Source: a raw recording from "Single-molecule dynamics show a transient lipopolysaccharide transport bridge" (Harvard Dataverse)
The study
The authors label one subunit at a time of the LPS transport machine (LptA, B, C, D or E), which carries LPS from the inner to the outer membrane, and film single molecules by TIRF in bacteria (inferred to be live Escherichia coli).

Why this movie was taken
It is one of several recordings of labelled LptB, the cytoplasmic ATPase of the inner-membrane complex, in cells with an arabinose-inducible LptC-LptA fusion. This one is induced according to its file name (concentration unknown); others are uninduced controls. The set allows LptB spots to be compared with and without the fusion. Grey is LptB fluorescence (tag and dye unknown); cell outlines are not shown. The movie has 150 frames, 0.50 s apart, 0 to 74.8 s by file timestamps, the start of a 200 s recording; no stimulus during it. It is a 30.7 µm square crop at 0.080 µm per pixel, smoothed and background-subtracted, with fixed contrast and no bleach or drift correction. Only the coverslip side of cells is lit. Bleaching, blinking, leaving the lit zone and dye stuck to glass cannot be told apart directly. Brightness and spot counts are not comparable between movies.

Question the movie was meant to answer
With the LptC-LptA fusion induced, how do individual LptB spots behave over time in position, brightness and persistence?

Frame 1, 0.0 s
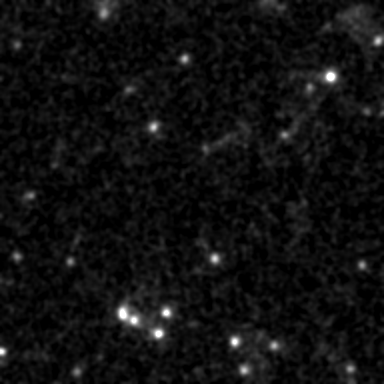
Each LptB molecule is one half of an ATPase pair on the cytoplasmic face of the inner membrane. In other work, LptB2 powers LptF and LptG, which extract LPS from that membrane and pass it to LptC; LptA then forms a periplasmic bridge to LptD and LptE, which insert LPS into the cell surface. LptB never touches the outer membrane, so its motion reports what its complex is attached to: an unbridged complex should diffuse in the fluid inner membrane, whereas one bridged to the outer membrane, where proteins barely move, should be held nearly still. The induced LptC-LptA fusion joins two bridge parts covalently, and the movie tests how long LptB spots then stay in place.

At the start, roughly two dozen LptB signals appear as compact, round spots, as expected for molecules that moved little during the exposure. Some sit micrometres apart, but four or five crowd together, probably on one cell or neighbours, and the elongated one probably holds two unresolved emitters. Brightness varies, perhaps from one or two labelled LptB per complex, or from depth in the lit zone. Faint elongated haze may be cell bodies, with fast-moving LptB or autofluorescence. One frame cannot separate bridged LptB from dye stuck to glass.

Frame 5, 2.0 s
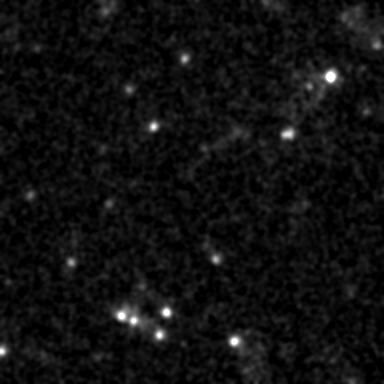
Most bright LptB molecules stay bound to something immobile. The brightest spot, the two well-separated ones in the upper left and those in the crowded group move about 0.1 µm or less in 2 s. An untethered inner-membrane complex would typically wander several tenths of a micrometre in that time, so these LptB are probably held by a bridge to the outer membrane, though dye stuck to glass would look the same.

About half a dozen dimmer spots vanish without a visible track. Two go between 0.5 and 1.0 s, and others fade over several frames. Bleaching could explain this, as could a bridge breaking and its LptB diffusing too fast to form a spot.

The elongated spot turns round between 0.5 and 1.0 s, supporting the earlier guess of two emitters, one now dark. Conversely, a dim spot becomes brighter and wider by 0.5 s and stays so, probably because a second LptB was captured beside it or a dye recovered from a dark state.

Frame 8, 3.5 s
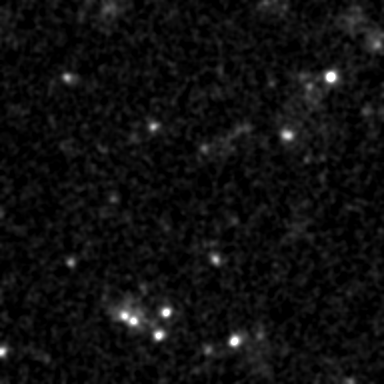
Most LptB stays held, but one dim spot now behaves like an untethered complex. It lies below the isolated upper-left spots and shifts about 0.7 µm between 2.0 and 2.5 s, comes partly back by 3.0 s, then hardly moves. Diffusion in the inner membrane would produce such wandering, although two blinking molecules could imitate it. By contrast, the brightest spot and several others remain within about 0.1 µm.

A new LptB spot appears in the upper left by 2.5 s, brightens and stays put, probably a mobile complex captured by a bridge, or a dye recovering. Two spots nearby vanish where they stood, one by 2.5 s and the other by 3.0 s; bleaching or release could explain both.

In the crowded group, one LptB dims at 2.5 s and recovers in place by 3.5 s, so lost light need not mean release. Its leftmost neighbour shifts about 0.2 µm, through slight mobility or an unresolved second emitter going dark.

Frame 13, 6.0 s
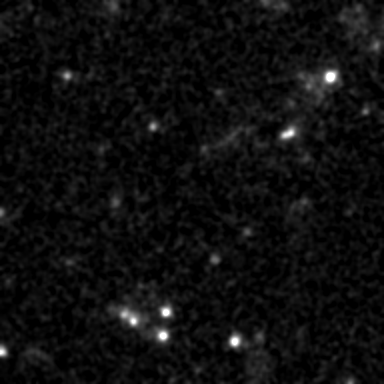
Most bright LptB remains held, but some attachment sites now show small movements or short visits. In the crowded group, the lowest LptB shifts about 0.3 µm sideways between 3.5 and 5.0 s, passes through intermediate positions, then stays put. That is too little for free diffusion, so its complex may have slipped between nearby anchor points, or one emitter may have faded as a neighbour lit up. The brightest LptB and three others move less than 0.1 µm.

Between the crowded group and its bright neighbour to the right, an LptB that is faint at 3.5 s flares at 4.0 s to match the brightest members of the group and is gone by 4.5 s, perhaps a brief capture and release, or a dye blinking. Another LptB appears at 5.0 s in mid-field, well away from the group, holds its place and dims by 6.0 s. The LptB below the brightest one becomes elongated from 5.5 s, suggesting a second emitter nearby or motion during exposure. A left-hand LptB dims, recovers in place and fades again, again showing that lost light need not mean release.

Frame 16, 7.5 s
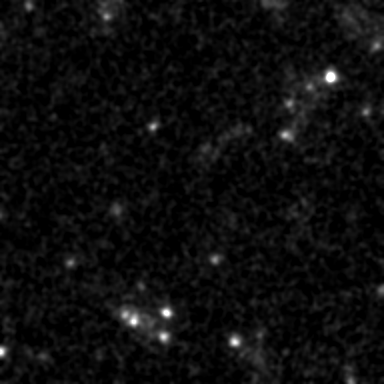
Most bright LptB stays anchored, including the brightest molecule, the crowded group and its bright neighbour. The lowest LptB in the group stays within about 0.15 µm after its earlier shift, so it is still held.

The LptB signal below the brightest one keeps two ends until 7.0 s, then its right end fades while the left stays in place. This favours two anchored emitters roughly half a micrometre apart over motion during exposure.

Between these signals, one dim LptB spot strengthens from 6.5 s and stays within about 0.1 µm, and a second sharpens within the haze near the brightest LptB. The haze itself changes shape between frames, as mobile LptB sweeping through a cell might make it. These spots may therefore be newly captured complexes, though recovering dyes would look alike.

The far upper-left LptB dims sharply by 6.5 s and is gone by 7.5 s without a track, through bleaching, blinking or release. At mid-left, a blurry LptB shifts about 0.5 µm by 6.5 s, then holds, suggesting brief mobility before recapture, or a switch between emitters.

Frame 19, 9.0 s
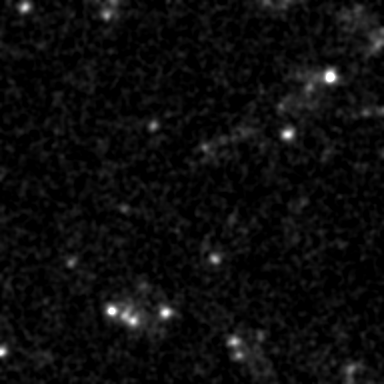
Capture and loss of LptB now appear within one crowded group while most other bright molecules stay anchored. A new LptB spot appears at the group's left end by 8.0 s, shifts about 0.2 µm as it brightens, then settles by 9.0 s. A mobile complex stopping at a bridge would look like this, as would a recovering dye. The lowest LptB barely moves until 8.5 s, then vanishes within one frame, through bleaching, blinking or release. Since the new spot came first, it is not this molecule relocated.

The group's bright right-hand neighbour dims in place as a second LptB appears about 1.1 µm away by 8.5 s and stays. One emitter may have left and been recaptured, but independent dye changes are equally possible. At the lower right, an LptB seen only in the first second and then dark for about 7 s shines again at 8.5 s within 0.1 µm of its old place, as a recovering dye on a complex still held there would, or as a second capture at one anchor.

The blurry mid-left LptB jumps about 1.1 µm by 8.0 s, then drifts and dims. This weakens the earlier recapture reading: it was probably still mobile or only briefly held.

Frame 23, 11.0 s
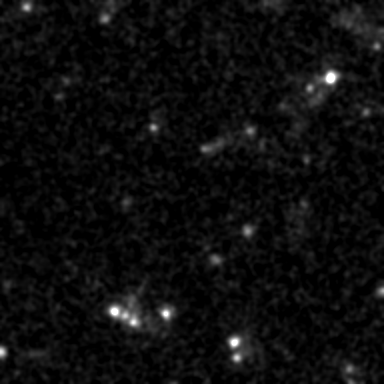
LptB turns over at several sites while the brightest molecule and most of the crowded group stay anchored. Below the brightest one, the remaining LptB signal loses about half its light by 9.5 s, dims again by 10.0 s and is gone by 10.5 s, all without moving. This graded loss suggests that even this end held more than one labelled LptB, as paired subunits or clustered complexes could. Bleaching or successive releases would both fit.

Two LptB spots appear and hold within about 0.1 µm: one in mid-field by 9.5 s, the other emerging from elongated haze at 10.0 s and sharpening by 10.5 s. The mid-field one lies within 0.1 µm of the LptB that flashed there at 5.0 to 6.0 s, so a recovering dye, or an anchor catching a second complex, explains it better than capture at a new place. The other could be a mobile complex caught by a bridge, though a recovering dye would look similar. The haze beyond it condenses into a streak by 11.0 s, probably LptB moving during exposure.

The LptB near the mid-field spot fades and partly recovers in place, so it was not relocated. The crowded group's leftmost LptB creeps about 0.2 µm toward its neighbours, so it is confined rather than fully still.

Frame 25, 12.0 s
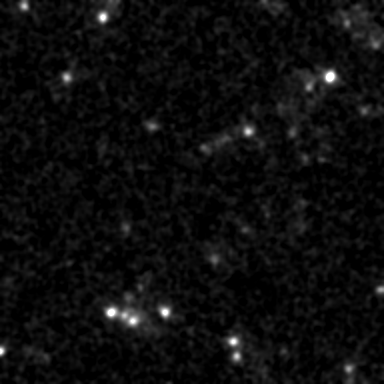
Most LptB stays anchored, but one dim, blurry LptB at mid-left looks unheld. It shifts about 0.7 µm by 11.5 s and about 1.8 µm by 12.0 s. Free diffusion could cause this, although the second step is long for a large membrane complex, so successive sightings of different molecules are also possible.

The LptB beside the elongated streak brightens in place at 12.0 s, after the streak's light spreads along its length at 11.5 s. A mobile LptB may have been caught beside one already held, or a dye may have recovered. In the upper left, another LptB strengthens by 11.5 s and stays, within about 0.1 µm of the one that was lost by 7.5 s. Returning to the same spot after 4 s of darkness, it is more like a held complex whose dye recovered, or one anchor used twice, than a chance new capture. Conversely, the right-hand mid-field LptB almost disappears in place at 12.0 s.

The crowded group's leftmost LptB moves back away from its neighbours by about 0.25 µm, more than the roughly 0.1 µm shift shared by many spots, which is probably stage drift. Its reversal supports confined motion around an anchor rather than steady travel.

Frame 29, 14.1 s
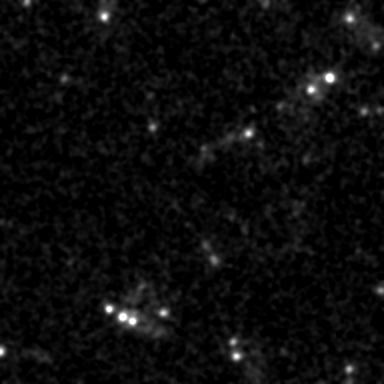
Immobile LptB gains light at three sites while most long-held molecules remain anchored. Beside the brightest molecule, an LptB that was dim in the haze strengthens over about 1.5 s, shifting about 0.2 µm. In the far upper right, another shifts about 0.4 µm, then holds from 13.1 s as it brightens. Both lie in diffuse signal, probably mobile LptB in a cell, which fits capture from that pool, though a recovering dye would also fit.

In the crowded group, the middle LptB brightens in place, while the leftmost one dims and shifts about 0.3 µm sideways from 13.6 s, as a loosely confined complex or unresolved emitters would. The bright right-hand neighbour dims without moving. In the lower pair, about 1.3 µm apart, the upper LptB dims and the lower brightens, with no sign of exchange between them.

The wandering mid-left LptB pauses until 12.6 s, then disappears. An upper-left one drops sharply at 12.6 s but partly recovers in place, favouring blinking over release.

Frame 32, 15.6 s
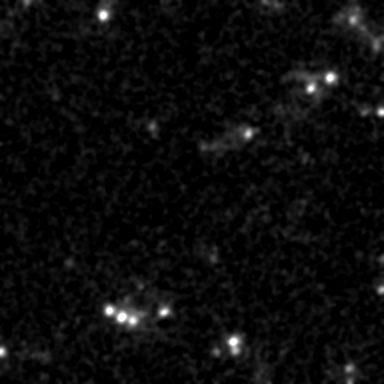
Most long-held LptB stays anchored, but the signal at one site flickers. In the far upper right, the recently brightened LptB dims from 14.6 s and spreads into haze at 15.1 s, leaving a weaker spot about 0.3 µm away by 15.6 s. Something is therefore still held near this site: partial blinking, or one of two close emitters going dark against mobile haze that was already there, explains this at least as well as release.

In the lower pair, the upper LptB brightens in place to 15.1 s as the lower nearly disappears; at 15.6 s light returns about 0.4 µm closer to the upper one, and a dim spot appears to their left. The earlier finding of no exchange is less secure: one complex may have moved between anchors, or dyes may have changed independently.

Two dim mid-field LptB signals fade in succession without tracks. The crowded group holds its positions, including the previously loose leftmost LptB. Beside the brightest LptB, a streak nearly 4 µm long at 15.6 s probably records mobile LptB passing anchored molecules.

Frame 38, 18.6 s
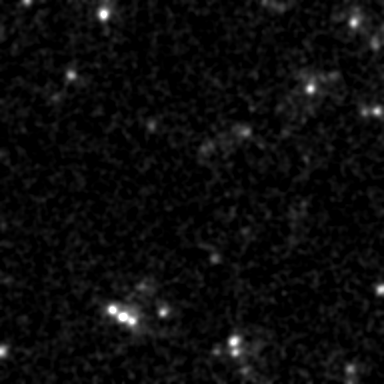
The brightest LptB is lost while its neighbour stays held. Nearly still since the start, it vanishes between 15.6 and 16.1 s and does not return. This abrupt loss could be bleaching or a broken bridge. The shifting haze left at its site fits mobile LptB, but that haze was already there, so it does not prove release.

Three arrivals fall where LptB has been held before. One sharpens at 16.6 s, and is gone by 17.1 s, within about 0.2 µm of the left end of the signal that faded below the brightest molecule by 10.5 s. Another, about 1.7 µm below the lower pair, appears by 17.1 s where an LptB was lit during the first 1.5 s, then fades from 18.1 s; both pair members remain, so neither relocated there. An upper-left LptB lights and brightens from 18.1 s, the third time within about 0.2 to 0.3 µm of that place. Chance captures from a mobile pool should scatter over the cell, so held complexes with recovering dyes, or anchors that catch repeatedly, fit better.

The streaked mid-field LptB gradually dims and blurs. The far upper-right LptB holds within about 0.2 µm and sharpens again. The crowded group stays, with its leftmost LptB again creeping about 0.2 µm inward.

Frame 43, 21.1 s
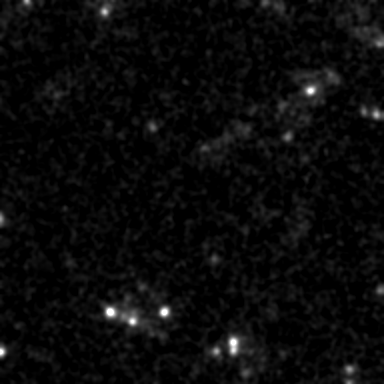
Several anchored LptB complexes stop giving a fixed signal, including a long-held one. The middle LptB of the crowded group stays bright and nearly still until 20.6 s, then is gone by 21.1 s, leaving only faint haze between its two neighbours, which remain. Neither neighbour moves far enough to account for it. It had been about half again as bright as they were, yet it lost nearly all that light in one step, which suits one bright dye going dark or a whole complex leaving better than two dyes bleaching separately.

The far upper-right LptB holds to 20.1 s, dims at 20.6 s and is replaced by haze; since that haze was there before, bleaching, blinking and release all remain possible. The upper-left LptB that relit at 18.1 s fades from 19.6 s and is gone by 20.6 s, so that visit lasted about 2 s. Below the lost brightest molecule, the old left-hand site glows faintly again at 21.1 s.

In the mid-field streak, one end sharpens at 19.1 s, then light spreads along its length and favours the other end by 20.6 s, probably LptB moving within one cell. The lower pair's upper LptB dims at 20.1 to 20.6 s but recovers in place, favouring blinking over release.

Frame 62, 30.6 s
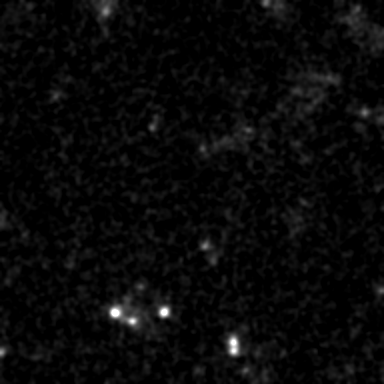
Two crowded-group LptB complexes stay tethered while the leftmost site changes. The lower and right-hand spots move less than 0.1 µm over 9.5 s, far too little for free diffusion in the inner membrane. The leftmost LptB dims by 24.1 s, is barely visible at 26.1 s, and light returns bright by 29.1 s about 0.35 µm further inward. A neighbouring emitter may have lit up or been captured as the first was lost, which makes my earlier picture of one complex creeping around an anchor less secure, though it may still have slipped.

The LptB beside the lost brightest molecule, dimmed at 24.1 s and bright again at 26.1 s, is gone by 27.6 s with mobile-looking haze remaining; bleaching or release would fit.

Shorter visits continue, several at old sites. Two dim mid-field spots show only at 24.1 s. By 29.1 s another LptB appears about 1.2 µm from a dim, long-held one, at a place that glowed at 14.1 s, then strengthens as that one fades, so both coexisted and this is not simple relocation. At 29.1 to 29.6 s an LptB flashes below the lost brightest molecule, at the right-hand end of the signal that emptied there by 10.5 s. Such returns point to fixed emitters or reused anchors. The lower pair persists.

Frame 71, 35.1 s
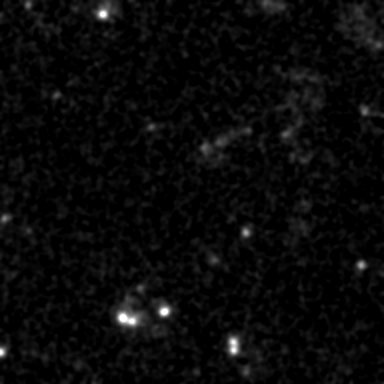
The crowded group's middle LptB site is lit again as the leftmost signal gives way. The leftmost LptB creeps about 0.2 µm inward until 33.1 s, and at 33.6 s the light is centred about 0.35 µm further on. At 34.1 s the signal is elongated and about half again as bright as before or after, so two emitters probably overlap. By 35.1 s only the inner one remains, about 0.7 µm from the start and within 0.1 µm of where the middle LptB vanished at 21.1 s, with similar brightness. A recovering dye on a complex that never left, or a second capture at the same anchor, explains this more simply than one complex slipping exactly onto that site, which is not excluded. The lower and right-hand LptB move less than 0.1 µm.

In the upper left, an LptB sharpens and brightens within haze, remaining within about 0.3 µm: capture from mobile LptB, or dye recovery. A mid-left LptB shines from 31.6 to 34.6 s with strong flicker. At the right, an LptB last seen in the first second returns by 34.1 s within about 0.1 µm and holds. A far upper-right LptB is bright at 33.6 to 34.1 s but faint by 35.1 s.

In mid-field, the upper LptB fades by 33.1 s; the lower one brightens in place at 33.6 s and dims again by 34.6 s as light returns about 3.4 µm away, at a site already lit at 5 and 10 s. The lower pair persists.

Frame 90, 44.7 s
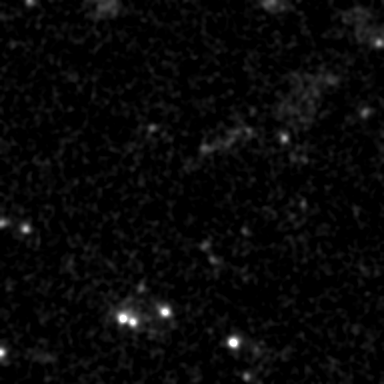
The crowded group's LptB complexes are now all firmly held, including the one regained at the middle site. Its three bright spots move less than 0.1 µm over 9.6 s, so whether that LptB recovered, was newly caught or slipped there, its anchor is stable.

In the lower pair, the lower LptB is bright at 36.6 s, only a faint tail by 38.2 s, and gone by 40.2 s. Its partner dims strongly to 43.2 s and recovers in place by 44.7 s, which favours blinking over release. The upper-left LptB holds to 38.2 s, then disappears by 40.2 s into haze; bleaching or release would fit.

Other attachments look brief, and most revisit old sites. The mid-field and right-hand arrivals fade by 36.6 s. The mid-left LptB, dark since 35 s, is lit again by 40.2 s, vanishes at 43.2 s and returns within about 0.4 µm, through blinking or recapture. An LptB at the lower left glows from about 40 to 43 s within 0.1 µm of one lost in the first second. Another sharpens by 44.7 s below the right-hand haze, again at the left-hand end of the signal that emptied there by 10.5 s. Fixed emitters that cycle through dark states, or reused anchors, fit this better than random captures.

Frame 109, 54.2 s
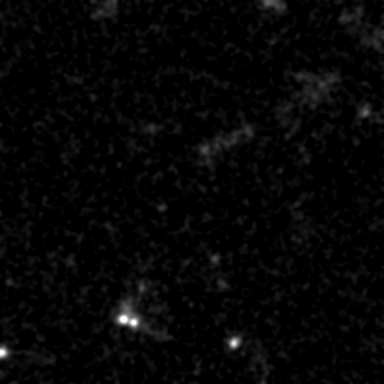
The count of anchored LptB complexes falls as losses outpace captures, but a few tethers remain firm. In the crowded group, the two left-hand LptB move less than 0.1 µm in 9.5 s, so the one regained at the middle site is still secure. Their right-hand neighbour, held since the start, stays nearly still to 50.2 s and is gone in the next frame, and no bright spot appears nearby. Such steady loss without replacement fits cumulative bleaching, though release cannot be excluded.

The mid-left LptB shifts about 0.35 µm as it brightens at 46.2 s, dims at 47.7 s and is gone by 49.2 s, as a loosely held complex might. The LptB below the right-hand haze is gone by 46.2 s, so that return was brief; another at the right shows for only about a second around 49 s.

The lower pair's surviving LptB stays in place but dims. Elongated mid-field haze persists, and haze around the crowded group changes shape, consistent with mobile LptB moving past the anchored molecules.

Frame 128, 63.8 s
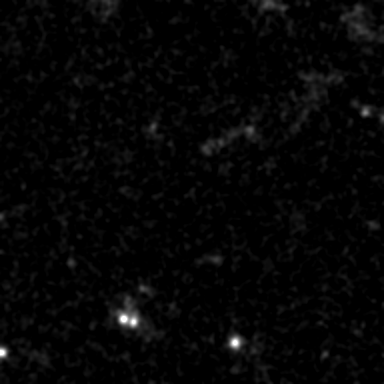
The few remaining LptB complexes stay anchored, and the earlier fall in their number has slowed. The crowded group's last two bright LptB move less than 0.1 µm over 9.5 s. The right-hand one dims at 55.7 s and recovers in place, more like blinking than release. Haze keeps changing shape around them, so mobile LptB probably shares their cell, making stuck dye less likely here, though not excluded.

The lower pair's surviving LptB brightens in place by 57.2 s, fluctuates and is brightest at 62.2 s. Its earlier dimming was therefore reversible rather than progressive loss; dye fluctuation or changing depth in the lit zone could explain it.

Few spots arrive, and they are weak. One LptB to the upper left of the crowded group is clear at 60.7 s and fades by 63.8 s, within 0.1 µm of the left-hand LptB last bright at 9.5 s. A long dark state of one dye, or an anchor catching again after about 50 s, explains that coincidence better than a random capture. The right-hand LptB persists with fluctuating brightness. The elongated mid-field haze shifts its brighter end, as LptB moving within one cell would produce.

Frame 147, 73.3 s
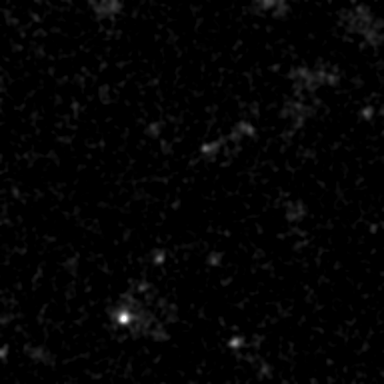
The crowded group is down to one firmly anchored LptB, and a second long tether ends. Its right-hand partner, about 0.8 µm away, dims slightly by 67.8 s and is gone by 68.3 s without moving, leaving faint haze at the site. Bleaching or release would both fit, since haze was already there. The survivor moves less than 0.1 µm and has held its place since about 35 s, while the shifting haze around it is still best read as mobile LptB in the same cell. At the left edge of the view, an LptB that had stayed fixed and bright since 0 s loses most of its light between 72.8 and 73.3 s, an abrupt end to a stay of over 70 s.

The lower pair's surviving LptB stays in place but dims strongly by 66.8 s, then only fluctuates. Having recovered from such dips before, it has probably not been released.

Other signals are weak and short. In the upper left, one LptB is clear at about 65 to 67 s, then fades; a second sharpens briefly near 68.8 s, but it is the dim LptB held there since the start, fluctuating in place. From 68.8 to 70.3 s an LptB lights below the right-hand haze, at a site lit several times before. By 73.3 s, a dim LptB appears several micrometres above the group, too far for the lost partner to have simply relocated within one cell.

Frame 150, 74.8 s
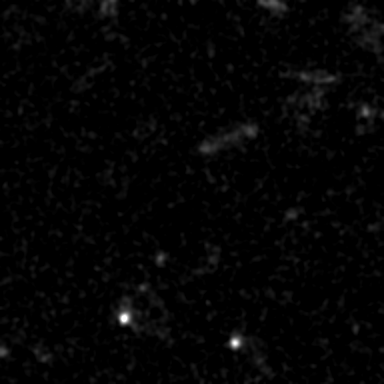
The longest-held bright LptB regains its light without moving, so its complex was probably never released. The lower pair's survivor, dim at 73.3 s, brightens within one frame and stays bright, moving about 0.1 µm or less. That confirms the earlier reading of reversible dimming, through dye fluctuation or changing depth, although a second LptB stopping at the same site could add light too. The crowded group's last LptB also stays fixed and bright amid shifting haze.

Haze remains around these few tethers. The mid-field haze evens out between its two ends and stretches as a rod nearly 5 µm long at 74.8 s, about the size of one cell, with both ends brighter than the middle. LptB roaming an inner membrane during the exposure would look like this, but the rod's middle is as bright as at 0 s while the anchored spots have mostly gone, so autofluorescence or a large unlit reserve must contribute if LptB makes this light. The dim LptB above the group holds its place, while the one to its right fades into faint haze by 74.8 s, through bleaching or release. The movie thus ends with long-lived anchoring at a few sites and brief stops elsewhere, but it cannot say how much of the decline is bleaching.

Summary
LptB is half of the ATPase that powers LPS extraction from the inner membrane. In other work, a periplasmic LptA bridge links this complex to the outer membrane, where proteins are held in islands (PMC5852019), so a still LptB suggests a bridged complex and a wandering one an unbridged complex.

At 0 s, roughly two dozen LptB spots were visible, and most bright ones moved 0.1 µm or less over the first 2 s. Other LptB wandered or appeared as shifting haze, probably mobile complexes, and several showed only briefly. The brightest molecule held nearly still until it vanished between 15.6 and 16.1 s. In the crowded group, the middle spot vanished by 21.1 s and its site was lit again by 34 to 35 s as the leftmost signal gave way; the right-hand member was lost just after 50 s and another by 68.3 s. A bright LptB at the edge of the view lasted from 0 to 72.8 s. By 74.8 s, two bright anchored signals remained, with weak spots and elongated haze. Loss of light could be bleaching, blinking or release.

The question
Partly answered. With the fusion induced, many bright LptB spots keep their position within about 0.1 µm for seconds to tens of seconds; the lower pair's survivor occupies one site throughout. A minority shift by 0.2–0.7 µm, and dim ones last only a few frames. Brightness fluctuates, often recovering in place (43.2–44.7 s; 73.3–74.8 s), and many spots disappear abruptly without a track. More than half of the appearances after 5 s (30 of 53) fall within about 0.2 µm of a place that was lit earlier and had been dark for at least 2 s, although such places cover only about 1% of the field. Most arrivals are therefore not random new captures. Uninduced recordings also contain LptB that stays within about 0.1 µm for 20 to 75 s and sites that relight, so neither stillness nor return requires the fusion. The movie cannot give bridge lifetimes, because bleaching is uncorrected, nor exclude stuck dye, nor by itself show an effect of the fusion.

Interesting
1. Anchor sites light repeatedly. The crowded group's middle LptB vanished by 21.1 s, and by 35.1 s one was held within 0.1 µm of that place; the site below the brightest molecule, which emptied by 10.5 s, lit again near 16.6, 21.1, 29.6, 44.7 and 69 s at one or other of two points about 0.5 µm apart. An outer-membrane LptD–LptE could outlast one bridge and catch another, but a dye cycling through long dark states on one held complex, or on glass, would do the same. Confidence in the returns is high, in reuse low. Label LptD and LptB in two colours and test whether returns coincide with LptD.

2. Haze outlasts the bright spots. The mid-field rod's middle shows no fading over 75 s, and the haze around the lost brightest molecule only about halves, while most anchored spots go dark. Mobile LptB exchanging with unlit membrane would bleach more slowly than anchored LptB, making the anchored fraction appear to fall, but a rod that does not fade at all may be autofluorescence. Confidence is moderate. Film unlabelled cells, and vary laser power and frame interval; bleaching losses should follow light dose, release elapsed time.

3. The rod's ends outshine its middle, by roughly one and a half to two times through most of the movie. LptB may linger near cell poles, or projection and brief stops may brighten them. Confidence is low. Compare with cell outlines and a uniform membrane marker.

